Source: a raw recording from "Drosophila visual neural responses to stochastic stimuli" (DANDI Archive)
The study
The authors image neurons of the motion-detection circuit in the optic lobe of living fruit flies viewing visual stimuli. They alter ion channel expression in single cell types to ask how the timing of excitatory and inhibitory inputs relates to the speed tuning of the direction-selective T4 (light edges) and T5 (dark edges) cells.

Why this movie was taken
It is one recording of many, from a female that is, by its label (T4T5_GC6f_Mi1), a genetic control: Mi1 driver, no manipulation. Mi1 is an excitatory input to T4. T4 and T5 express GCaMP6f, which brightens as calcium rises; two-photon imaging, 930 nm excitation. Left panel: fluorescence at fixed contrast. Right panel: change from each pixel's 25th percentile in this clip (dF/F), black -51%, white +543%, dim pixels damped. The clip is the first 780 of 12762 raw frames, averaged in fours to 195 frames about 0.31 s apart (0 to 59.69 s, taking 13 Hz as correct; a series header says 3 Hz). Averaging hides faster events. Stimulus content and times for this clip, and the scale, are not stored. Stored frames appear already motion-corrected, so jumps or black margins may occur; stripes or uniform flicker are probably stray stimulus light. Bleaching is not corrected. The view may be rotated or mirrored.

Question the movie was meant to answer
In a control fly, does T4 and T5 calcium fluorescence change during a visual stimulus session, and if so where and when?

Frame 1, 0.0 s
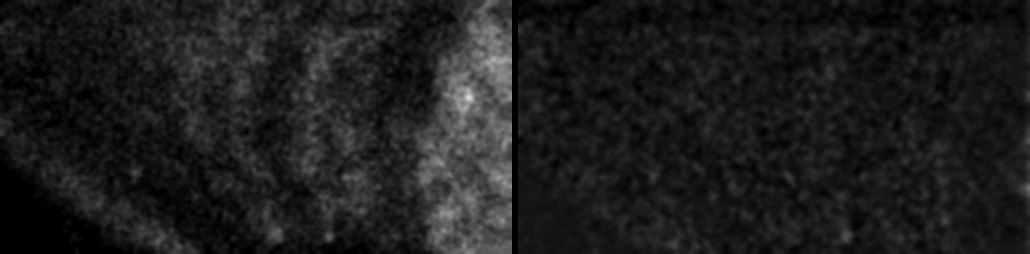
T4 and T5 are the first strongly direction-selective cells in the fly's ON and OFF motion pathways. From other work, T4 dendrites in medulla layer M10 receive most of their synapses from Mi1 and Tm3, plus probable inhibition at the dendrite base [PMC5435463], while T5 dendrites lie in lobula layer Lo1 [PMC6797552]. Differently timed inputs let motion in one direction depolarise the cell; calcium enters, and the axons report it in four lobula plate layers, each carrying one preferred direction [PMC5582866]. This fly is a genetic control, so Mi1 should keep its normal channels.

GCaMP6f outlines faint parallel bands, probably lobula plate layers. The brighter grainy region beyond a dark gap is probably the lobula plate cortex, where both cell types keep their cell bodies. On the opposite side, past fine fibres, a thin strip ends the labelled tissue. Since only T4 and T5 carry the indicator, this is more likely one of their dendritic layers, M10 or Lo1, than the edge of the brain.

The cells are near resting calcium: dF/F is low and patternless. The grainy region is bright because it holds more indicator, not because it is more active.

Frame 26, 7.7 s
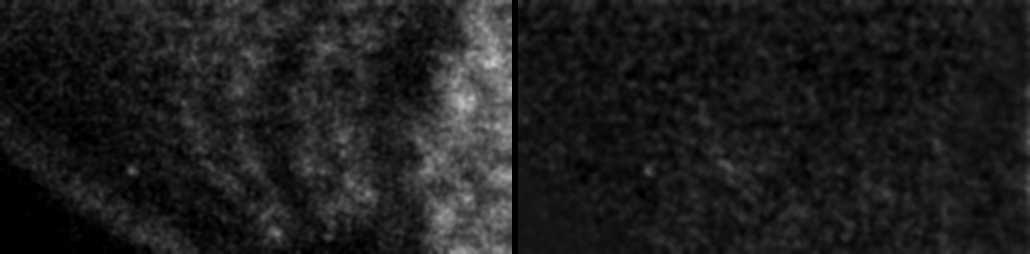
T4 and T5 stay close to resting calcium over these eight seconds, and no lobula plate layer lights up as a unit. The one early change is a weak rise in the first two seconds: the end of the thin strip nearest the bands is brightest at 0.3 s, the bands follow faintly, and both fade by about 2.5 s. Another control fly shows a similar small rise at the same moment, so it could be a visual response to the display or scanning light switching on, though that is a guess.

Around 3 s the brain shifts sideways for a moment. Outlines of the cell-body region, the fine fibres and the strip then appear in dF/F without a matching rise in the bands, which is what displacement rather than calcium would do. Isolated spots and streaks elsewhere barely exceed the noise and do not recur at the same place.

From about 4 to 7.7 s dF/F is flat. The cells are therefore probably receiving little effective motion drive, perhaps before a stimulus or with a steady screen; this quiet says nothing yet about their tuning.

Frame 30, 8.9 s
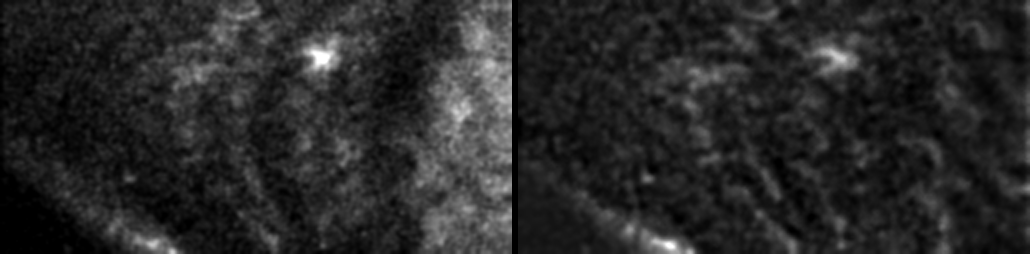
T4 and T5 begin their first coordinated response here. At 8.0 s terminals midway along the margin-side band brighten, and by 8.9 s activity has moved toward that band's far end, the end away from where the bands taper beside the strip. Over the same second a compact group in the band toward the grainy region climbs to about 2.6 dF/F, and the strip brightens at the end nearest the bands. A bright or dark edge crossing the fly's visual field would recruit retinotopic terminals in this piecemeal way, never a whole layer at once.

Another control fly brightens at the same moment and in much the same order, terminals midway along the bands first and its own strip within a second. Spontaneous activity would not keep time between animals, so shared visual drive is likely, although the stimulus times are not stored.

The brain also shifts sideways slightly. That redraws the outlines of the cell-body region in dF/F and displaces the small landmark spot. It does not explain the main signals, because the compact group and the strip still brighten when the shift is followed. The strip's rise therefore probably reports calcium in T4 or T5 dendrites.

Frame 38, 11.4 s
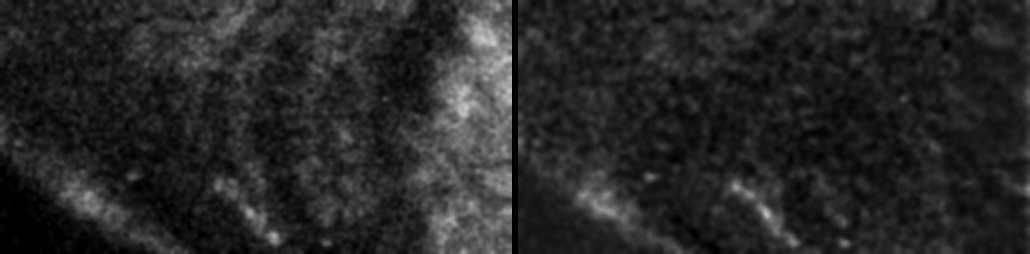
T4/T5 activity continues to travel, and a second wave starts before the first has gone. The compact group stays near 2.5 dF/F through 9.5 s, then falls to about 0.6 by 10.5 s, while terminals at the far end of the margin-side band take over between 9.5 and 10.2 s. A decline over about a second fits calcium clearance plus GCaMP6f's own off-rate. Along the strip the brightening moves away from the end nearest the bands and reaches the middle by 11.4 s, as dendrites of successive visual columns would do if an edge passed over them. Some cell bodies rise by roughly half, so the calcium signal probably spreads to, or also arises in, the soma.

At 11.1 s a beaded process lights up at the tapered end of the margin-side band, at about 1.5 dF/F, and by 11.4 s the signal covers more of its length. It is probably one or a few T4/T5 terminals starting a new sequence from the opposite end.

Faint glow over the unlabelled corner also begins to climb from about 9 to 10 s, as stray light from a brightening screen would.

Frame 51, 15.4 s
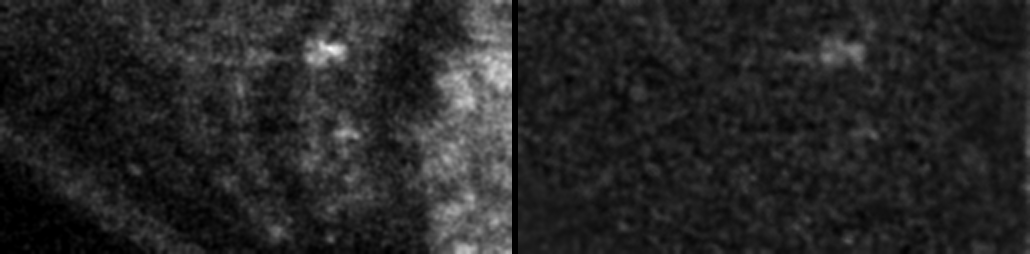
A second wave of T4/T5 activity runs along the bands, this time from their tapered end toward the far end. The beaded process of 11.1 s hands over to its neighbours at 11.7 s, terminals midway along the band toward the grainy region follow near 12.3 s, and a group beside the dark gap reaches about 2 dF/F at 12.6 s. A paired spot peaks near 13.5 s, and a patch at the far end strengthens to about 1.6 dF/F by 15.1 to 15.4 s, with a thin process leading to it that is possibly its axon. Such an orderly sequence fits an edge moving over the retinotopic map better than scattered spontaneous calcium. The strip fades from 11.7 s and is near rest by about 14 s, so its dendrites clear calcium as the wave ends.

Glow over the unlabelled corner reaches a plateau by about 13.5 s and stays there. If this is stray screen light, the screen has turned bright, the sweep was a light edge, and T4 rather than T5 carried most of the response. Signal appears in more than one band, so the direction cannot be assigned, and no layer is lit along its whole length at one instant.

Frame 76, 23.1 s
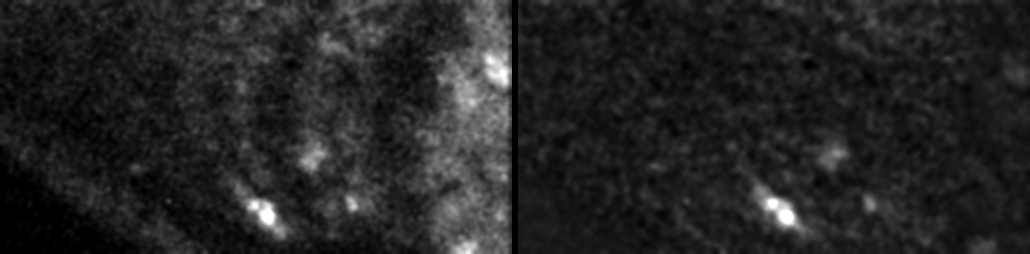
T4 and T5 return to rest while the screen probably stays bright, then start a new response at the end of the interval. The far-end patch falls from about 1.5 dF/F at 15.4 s to 0.4 by 16.9 s, as expected if calcium is cleared. The bands then stay quiet for about five seconds, apart from one site midway along the band toward the grainy region that holds roughly 0.5 dF/F. The glow over the unlabelled corner remains high, then starts to fall after about 20 s, so the screen may be turning dark.

At 22.2 s terminals at the far end of the inner bands rise weakly. By 23.1 s a two-lobed structure lights up at the tapered end of the margin-side band, jumping from about 1 to more than 4 dF/F within 0.3 s. The patch at the persistent site strengthens too, and a smaller spot appears beside it.

The strip stays at rest and the brain hardly moves, so this is almost certainly calcium. Another control fly also responds between 22 and 23.5 s, which favours visual drive over spontaneous activity. If the screen is dimming, a dark edge and therefore T5 are the likelier source, but that rests on reading the glow as stray light.

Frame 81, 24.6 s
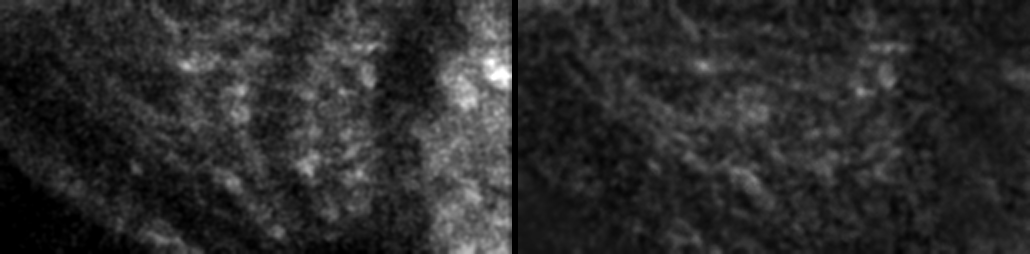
Activity passes between neighbouring T4/T5 terminals, running from the tapered end of the margin-side and middle bands toward their far end. The two swellings lit at 23.1 s join a longer rod by 23.4 s. By 23.7 s the newly lit end is strongest, at nearly 5 dF/F, while the original end has dropped below 2, so two neighbouring sites peak about 0.6 s apart. Electrical spread within one axon would be far faster, so several terminals in turn are likelier than one. T4/T5 terminals are retinotopic, and a moving edge would produce this order.

From 24.0 s a set of thin, oblique fibres lights up, converging on the active part of the band, and by 24.6 s weak, patchy dF/F covers several bands farther along. These fibres are probably the axons supplying the terminals. In another control fly a similar oblique bundle lights up at about 23 s and runs straight into the active layers.

The brain hardly moves through this second and the cell-body region barely changes, so neither displacement nor stray light explains the brightening. The strip stays dark until 24.6 s, which suggests that these terminals are not fed by the stretch of dendritic layer visible here.

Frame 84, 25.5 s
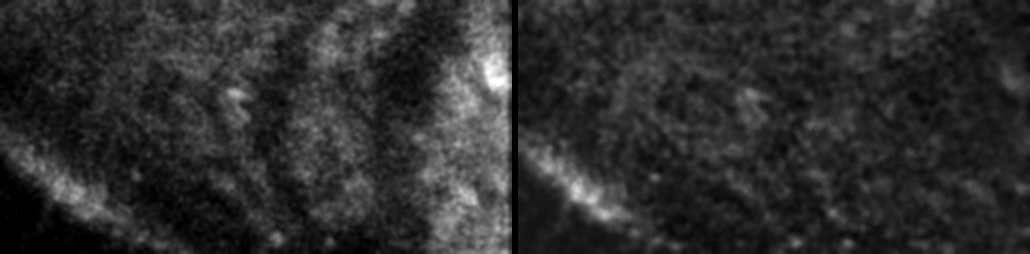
The T4/T5 wave reaches the middle and far parts of the bands, and a stretch of the thin strip becomes active too. Terminals in the middle band, already faint at 24.6 s, are brightest near 25.2 s and weaken by 25.5 s, continuing the run that began at the tapered end. Weak dF/F over several bands fades with them, so this looks like the tail of a visual sweep.

The strip brightens abruptly at 24.9 s in the half away from the bands' tapered end, dips, then roughly triples its resting fluorescence by 25.5 s. If the strip is a dendritic layer, this could be T4 or T5 dendrites in the part of the visual field now being stimulated.

The brain moves sideways at about the same moment, and grainy spots in the bands lose definition, so some change of focus probably contributes. Displacement alone is a weak explanation for the strip, since a shift at least as large near 3 s left this stretch almost dark, but movement in depth cannot be excluded. Another control fly shows no strip response at this time, which also argues for caution. No layer responds along its whole length at once.

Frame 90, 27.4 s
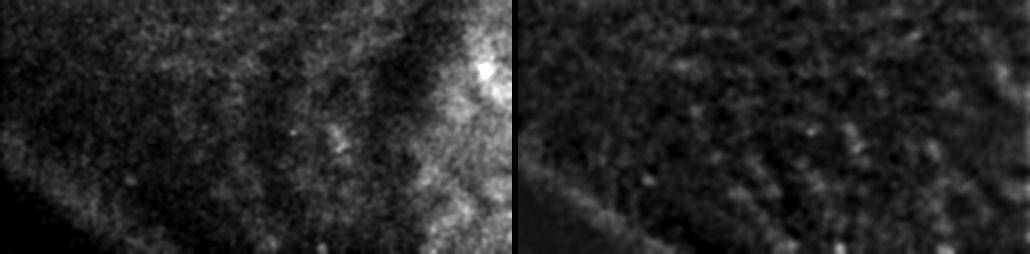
The T4/T5 response winds down while the brain is at its most displaced. The strip fades unevenly, recovering briefly at 26.8 s before weakening again by 27.4 s; this is a decline over two seconds or so, compatible with dendritic calcium being cleared, though refocusing could add to the flicker.

Meanwhile thin, roughly parallel streaks emerge across the bands from 26.2 s, are clearest at 26.8 to 27.1 s, then break into spots. They are fine fibres seen against a baseline taken from another position. Curved outlines appear in the cell-body region at the same time, which fits displacement better than coordinated calcium entry.

Two signals are more local. A thin process with a bright end, at the far end of the band beside the dark gap, is lit from 26.2 s and gone by 27.4 s. A small paired spot in the nearest band is clear from 26.8 s and persists. Either could be calcium in a few terminals, though movement could produce both. The middle-band pair has faded.

Glow over the unlabelled corner is almost back to its lowest level, so the screen is probably nearly dark and the sweep over.

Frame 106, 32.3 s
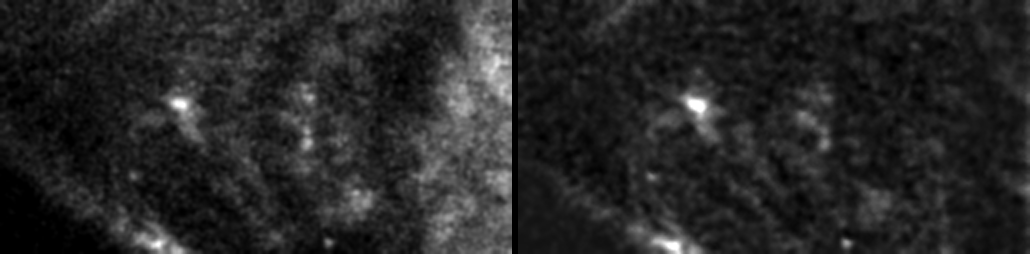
T4 and T5 rest for about three seconds, then begin a strong response that repeats one seen earlier. The strip fades by about 29 s and stays dark until 31.7 s, although the brain remains displaced by about as much as when the strip lit up near 8 s. Position alone therefore does not make it bright. The unlabelled corner is at its lowest, as expected with a dark screen. Thin oblique processes with weak dF/F are probably fibres seen out of register.

At 32.0 s terminals midway along the margin-side band start to brighten, and by 32.3 s they form a very bright spot of about 3 dF/F with two tapering arms. A beaded cluster lights up in the band toward the grainy region, a broader patch appears nearer the cell bodies, and the strip brightens at the end nearest the bands.

This is the order seen from 8.0 s, about 24 s earlier, and another control fly starts responding at 32.0 s too. A repeat at a fixed interval, shared between animals, points to a repeating visual stimulus. The strip and the terminals start together, as the dendrites and axons of the same motion-sensitive cells should.

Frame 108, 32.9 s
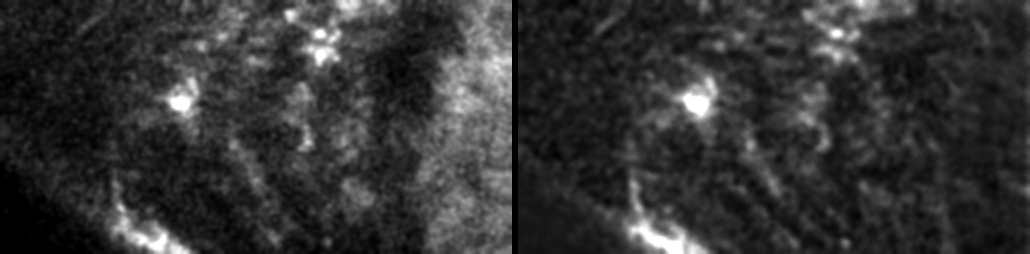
T4/T5 activity spreads quickly along the bands, making this the most widespread response so far. The margin-side terminals swell, gain a second lobe by 32.6 s and reach about 5 dF/F by 32.9 s while their tapering arms fade. The cluster in the band toward the grainy region persists as a hook, and a clumpy group near that band's far end appears at 32.6 s and is much stronger by 32.9 s. The recruitment runs toward the far end, as an edge crossing the retinotopic map would produce.

The strip brightens several-fold at the end nearest the bands, and a thin fibre lights up from it, curving toward the active margin-side terminals. This is the best anatomical clue so far: it looks like axons carrying signal from a T4 or T5 dendritic layer to the lobula plate, and another control fly shows an arc of fibres in the same place.

The brain's position changes little between 32.6 and 32.9 s and the landmark spot keeps its brightness, so movement is a poor explanation. The cell-body region changes only slightly yet. Activity remains clustered, with no band filled along its length at once, which is normal for a local moving edge.

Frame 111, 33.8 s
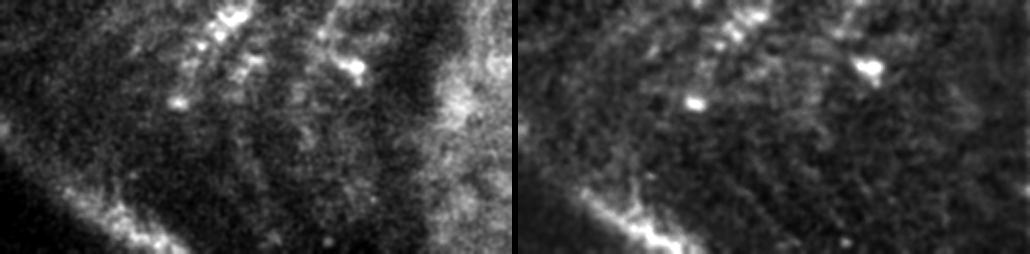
T4/T5 activity moves on along the bands, with some terminals clearing calcium as others take it up. The margin-side terminals peak at 32.9 s and lose their second lobe, falling from about 5 to 2 dF/F by 33.8 s. Over the same time a row of swellings toward the far end of that band brightens, clearest at 33.8 s and the nearest thing yet to recruitment along part of a layer. The clumpy group dims, while an intense spot of about 4 dF/F develops beside the dark gap. The hook and the elongated process fade.

The strip keeps pace: its bright stretch lengthens away from the end nearest the bands, and the curved fibre joining it to the bands weakens. Dendritic layer and terminals thus shift together, as a stimulus crossing a shared retinotopic map would make them. One cell body has risen by about 0.8, so the response reaches the soma.

Glow over the unlabelled corner rises between 32.9 and 33.8 s. If that is stray screen light, the stimulus is a light edge, which points to T4 and makes medulla layer M10 the likelier identity of the strip. The brain's position is nearly constant, so movement explains little of this sequence.

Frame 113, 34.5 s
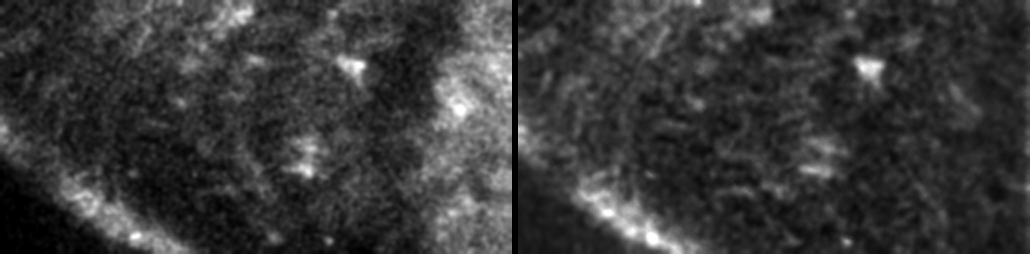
The first wave leaves the margin-side band, one terminal beside the dark gap stays high, and a second set of terminals starts up. The bright margin-side core is down to about 1 dF/F by 34.2 s, completing a fall from 5 that took some 1.3 s, which is compatible with calcium clearance and GCaMP6f unbinding. The row of swellings dims along its length by 34.5 s, its far end last.

The terminal by the gap keeps its place, easing only from about 4 to 3.4 dF/F, so sustained calcium is likely there. A new pair appears at 34.5 s midway along the band toward the grainy region, away from the fading far end, so a new sequence is probably beginning.

The strip reaches its greatest overall brightness at 34.5 s, and its strongest stretch has moved toward its middle, as expected if an edge is still passing over the dendrites. Horizontally smeared streaks in the same frame show a quick jolt of the brain, which blurs the new pair and could make one structure look like two. It does not account for the strip, which had been brightening steadily for two seconds.

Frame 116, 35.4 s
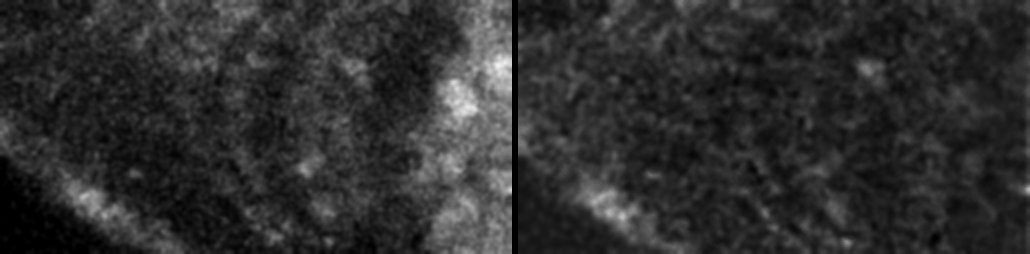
A short second wave crosses the inner bands toward their tapered end, opposite to the run of 32 to 34 s, and then the terminals recover. The pair seen at 34.5 s becomes one compact spot by 34.8 s, at about 3 dF/F, so it was probably a single structure split by movement. A smaller spot in the neighbouring band sharpens at the same moment. Both drop by 35.1 s just as an elongated process nearer the tapered end of these bands becomes clearest, and that fades in turn by 35.4 s. This handover fits terminals activated one after another by a moving edge. A reversed course in different bands could mean that another edge or direction is being reported, but the stimulus is not stored.

The terminal beside the dark gap stays in place and falls from 3.4 to 1.1 dF/F in about 0.9 s, as expected if calcium is cleared and GCaMP6f unbinds it.

The strip weakens but stays well above rest, so its dendrites recover more slowly than the terminals, or are still being driven. By 35.4 s most terminals are quiet, apart from modest signal at the gap and at the compact spot's site.

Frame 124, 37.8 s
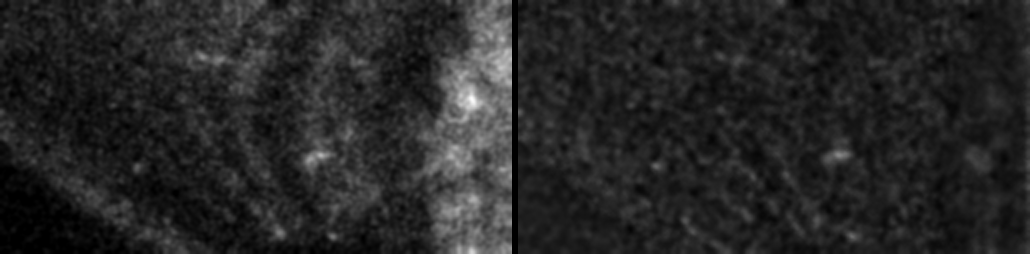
T4 and T5 complete their recovery here, except for one small group of terminals that stays active. The strip declines smoothly over more than two seconds and is nearly at rest by 37.8 s, as dendrites clearing calcium would. The terminal beside the dark gap drops to a low, fluctuating signal. The brain drifts back slowly over the same period, so a little of the fading could be refocusing.

In the band toward the grainy region, the site that lit at 34.8 s recovers to about 1.4 dF/F by 36.0 s and shows a short branch at 36.6 s. It then stays near that level, becoming compact and bright at 37.5 s and a tilted rod at 37.8 s. A persistence of two to three seconds, with the rest of its band quiet, outlasts a single transient and points to sustained or repeated calcium entry into one terminal or close neighbours. The same site held a weaker signal between about 13 and 22 s.

Glow over the unlabelled corner is high again, as it was then, so the screen is probably bright and steady. This terminal group may therefore respond to lasting light, or to residual flicker, rather than to a passing edge.

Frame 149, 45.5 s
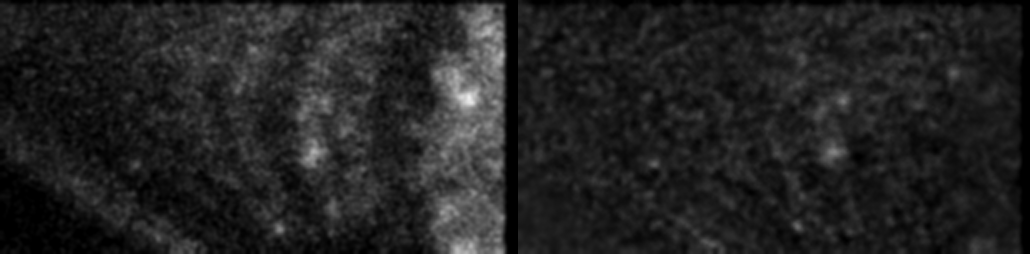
T4 and T5 stay mostly near resting calcium for nearly eight seconds, while one small terminal group in the band toward the grainy region holds a fluctuating calcium signal. The rod seen at 37.8 s dims to a diffuse spot by 39.1 s, is compact and brighter at 43.1 s, dips at 44.3 s and rises again by 45.5 s, averaging about 0.9 dF/F. This outlasts a single calcium transient followed by GCaMP6f decay, so repeated or sustained entry is plausible.

The glow over the unlabelled corner stays high throughout, as it did from about 13 to 20 s when the same site was also raised, whereas the site was silent when the glow was low. Neighbouring terminals gain only 0.1 to 0.2 dF/F, much of it probably stray light, so the site's larger signal is its own. It may report a steadily bright screen.

The brain drifts slowly, and a black edge left by motion correction widens from 43.1 s. Oblique processes sharpen and fade with it, so they are probably refocused fibres. By 45.5 s a weaker spot joins the active group farther along the same band, perhaps a neighbouring terminal.

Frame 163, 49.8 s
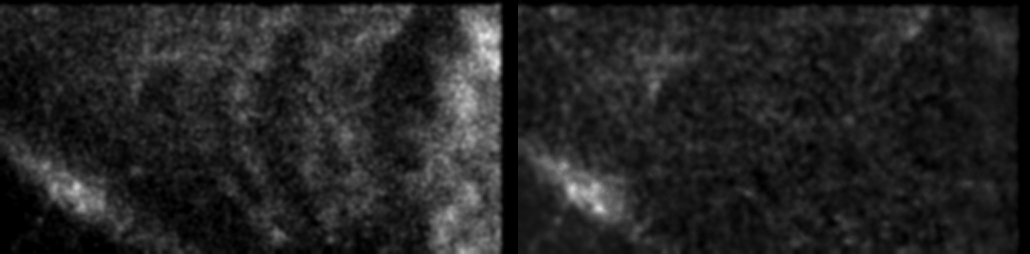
T4/T5 terminals respond in sequence again, this time running toward the tapered end of the two central bands. At 45.8 s a chain of swellings lights up midway along the band toward the grainy region. By 46.2 s its far end has joined, with diffuse dF/F in the neighbouring band. That neighbour then peaks at about 3.5 dF/F at 46.8 s, becomes a rod with bright swellings at 47.1 s and a fading process nearer the tapered end by 47.4 s. A hooked process beside it peaks with it.

Oblique fibres leading to these bands brighten from 46.8 s, as they did at 24 s, and spots midway along the middle band stay active from 48.3 to 49.2 s. Glow over the unlabelled corner falls from about 46 to 49 s, so the screen is probably darkening and T5 axons are the likelier source. The response comes about 23 s after the one at 23 s and coincides with activity in another control fly, but it travels the opposite way, as a reversed edge would.

At 49.5 to 49.8 s the strip brightens strongly in the half away from the tapered end. The brain jumps sideways at the same moment, so movement may contribute there.

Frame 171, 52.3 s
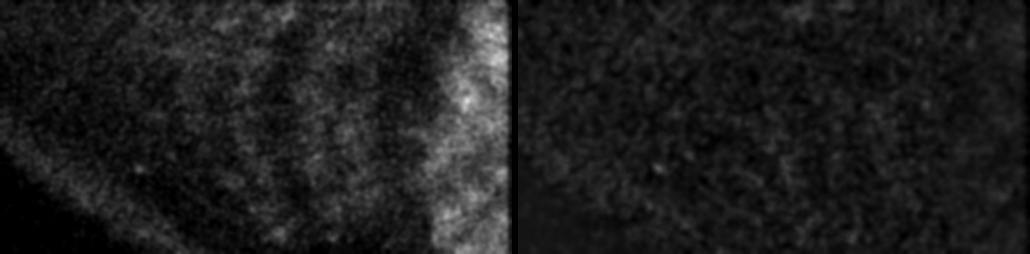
The T4/T5 response ends and the cells return to rest, apart from a brief signal in the strip and a few terminals. The strip's bright half peaks near 50.2 s, at about three times its resting fluorescence, then fades over roughly a second and is nearly gone by 51.4 s. This is the stretch that lit at the end of the 23 to 25 s response, at about the same delay, so it probably repeats with the stimulus. A sideways shift of the brain accompanies both, however, and reverses here by 51.1 s, so refocusing may shape its time course. The small landmark spot shows no clear dimming as the strip flares, which argues against a large change of focus.

A curved fibre between the strip and the bands is visible from 49.8 s and lost by 51.1 s, as the strip fades. A short beaded process beside the dark gap, at the far end of its band, is clear from 50.2 to 51.1 s and fades by 52.0 s. That slower course fits calcium in one axon's varicosities.

By 52.3 s dF/F is flat across the bands and the long-active site toward the grainy region is silent. Glow over the unlabelled corner is at its lowest, so the screen is probably dark.

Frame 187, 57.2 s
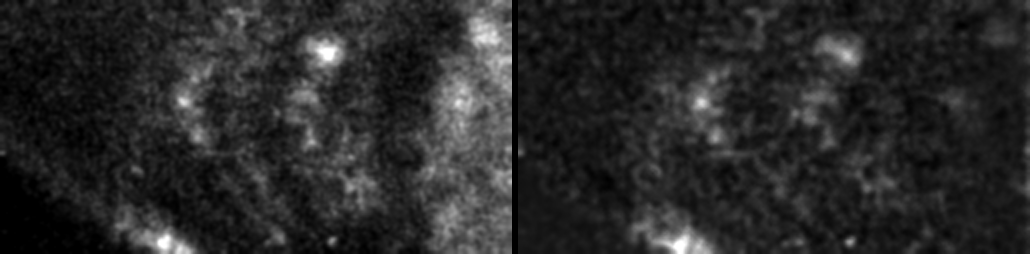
T4 and T5 rest for more than three seconds with the screen probably dark, then begin the same response for the third time. By 56.3 s an elongated process brightens weakly midway along the margin-side band. By 57.2 s that band carries a curved row of swellings, the band toward the grainy region shows an intense spot of about 2.5 dF/F near its far end with a broken chain along it, and the strip has lit at the end nearest the bands, to about three times its resting level.

The same places lit in a similar order from 8.0 and 32.0 s, so the interval is close to 24 s each time, and another control fly responds from 56.3 s as well. A repeating visual stimulus is the simplest explanation; arousal, struggling or refocusing would not keep such time in two animals. Two bands respond at once, so either the edge drives more than one directional subtype or it moves obliquely.

The brain shifts slightly as the response begins, and the landmark spot turns into a ring in dF/F. Its own brightness is maintained, so this is probably displacement with little defocusing, and it cannot account for the travelling pattern.

